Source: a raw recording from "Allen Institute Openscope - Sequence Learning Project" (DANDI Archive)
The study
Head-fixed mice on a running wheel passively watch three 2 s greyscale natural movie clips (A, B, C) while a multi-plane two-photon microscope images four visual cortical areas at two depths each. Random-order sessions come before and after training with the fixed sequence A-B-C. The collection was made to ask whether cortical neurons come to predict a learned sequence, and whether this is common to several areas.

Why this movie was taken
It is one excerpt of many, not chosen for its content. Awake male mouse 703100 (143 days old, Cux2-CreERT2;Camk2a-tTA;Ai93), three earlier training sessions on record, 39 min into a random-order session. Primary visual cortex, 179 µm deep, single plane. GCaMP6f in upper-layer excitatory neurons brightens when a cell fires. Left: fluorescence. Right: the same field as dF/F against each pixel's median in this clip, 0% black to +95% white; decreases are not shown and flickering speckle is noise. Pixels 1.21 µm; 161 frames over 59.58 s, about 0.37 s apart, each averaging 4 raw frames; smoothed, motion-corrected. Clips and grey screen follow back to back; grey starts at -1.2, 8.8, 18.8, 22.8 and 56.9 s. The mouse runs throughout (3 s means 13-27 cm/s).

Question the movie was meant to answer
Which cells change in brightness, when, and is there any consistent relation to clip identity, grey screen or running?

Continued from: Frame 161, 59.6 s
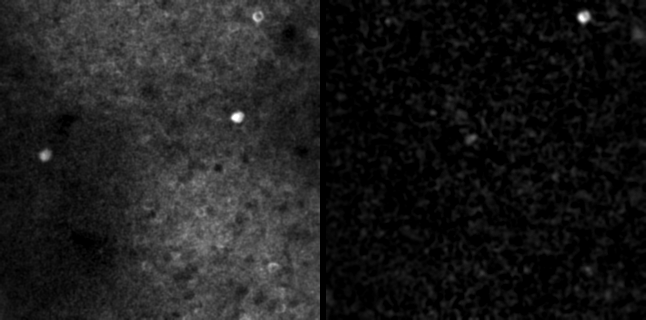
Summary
Upper-layer excitatory neurons in visual cortex spike when their combined inputs depolarize them. Each burst admits calcium, which GCaMP6f reports as a bright soma or cytoplasmic ring that fades as calcium is cleared. Over 59.6 s these cells fired sparsely and in turns, with lulls near 0, 6.3, 35.4 and 51.4 s and a wide group at 26.8-29.0 s, when C was shown twice in succession. Most flares lasted one to three frames.

The turns largely repeat with the stimulus. A neuron beside the dimmer bright soma fired 1.3-1.8 s into every complete C clip (nine of nine), and a lower soma 0.8-1.2 s into every B clip (eight of eight). One upper neuron fired in each of the four greys whose onset was shown. The dimmer of two persistently bright somata was the exception: it burst at 20.1 and 23.8 s in grey and at 30.5 s in A, and its signal halved in about 2 s.

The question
Yes for clip identity and, in one cell, for grey; running is untested. The stimulus log gives the clips. Besides the two cells above, three close neurons at the upper edge follow different moments: one 0.3-0.7 s into A, another 1.2-1.5 s into A, a third 0.7-1.1 s into C. A central and an upper-edge neuron fire as B ends, whatever follows. Response size varies several-fold, and one may nearly fail on a given pass. Of about fifty repeatedly active sites, twelve are tied to one stimulus and delay (shuffled labels, p<0.01; less than one expected by chance). Most others fired too rarely to judge. This agrees with other work, in which nearly all mouse V1 neurons were movie-tuned in spike recordings [PMC10619982] and few respond to any one image [PMC7018721].

Grey silences the clip-driven cells but recruits the upper neuron within about a second, after A, B or C alike. The dimmer bright soma fired in only two of the four greys, so it shows no consistent grey preference. Diffuse neuropil signal is about 2% above its median in C and about 2% below it late in A and in grey, while the steady bright cell barely changes, so focus is an unlikely cause. Running was continuous and did not track the diffuse signal; without rest its effect cannot be tested. The C-preferring neuron responded after A, B, C and grey alike, so the trained B-to-C order is not needed for it; one minute cannot show whether order changes its size.

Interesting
1. Two neurons are bright throughout, probably with indicator-filled nuclei, yet one bursts and the other shows no clear transient, here or in a minute from the same field eight days earlier. Nuclear GCaMP accumulation accompanies cell damage in cultured cortical neurons [PMC5904127], so the silent cell may be unhealthy or simply undriven. I am fairly sure of the difference, not its cause. Compare nuclear filling with decay and response across many cells.

2. Dendrites brighten with strong bursts (20.1, 24.2 s) and fade before their somata. Back-propagating spikes and fast extrusion are likely, but thin processes also sink into noise sooner. Faster, higher-magnification imaging with patch recording would separate these.

3. Neurons 10-35 µm apart follow different clips or moments: the bright soma and its neighbour, and the upper-edge trio. Mouse visual cortex mixes tuning locally with only weak clustering [PMC4974656], which fits. I am confident of the separate timing; receptive-field mapping would show which features each cell follows.

4. Several cells fire as B ends, in a frame that spans the switch, so a last scene and an offset response cannot be told apart. Freezing B's last frame, or cutting the clip early, would separate them.

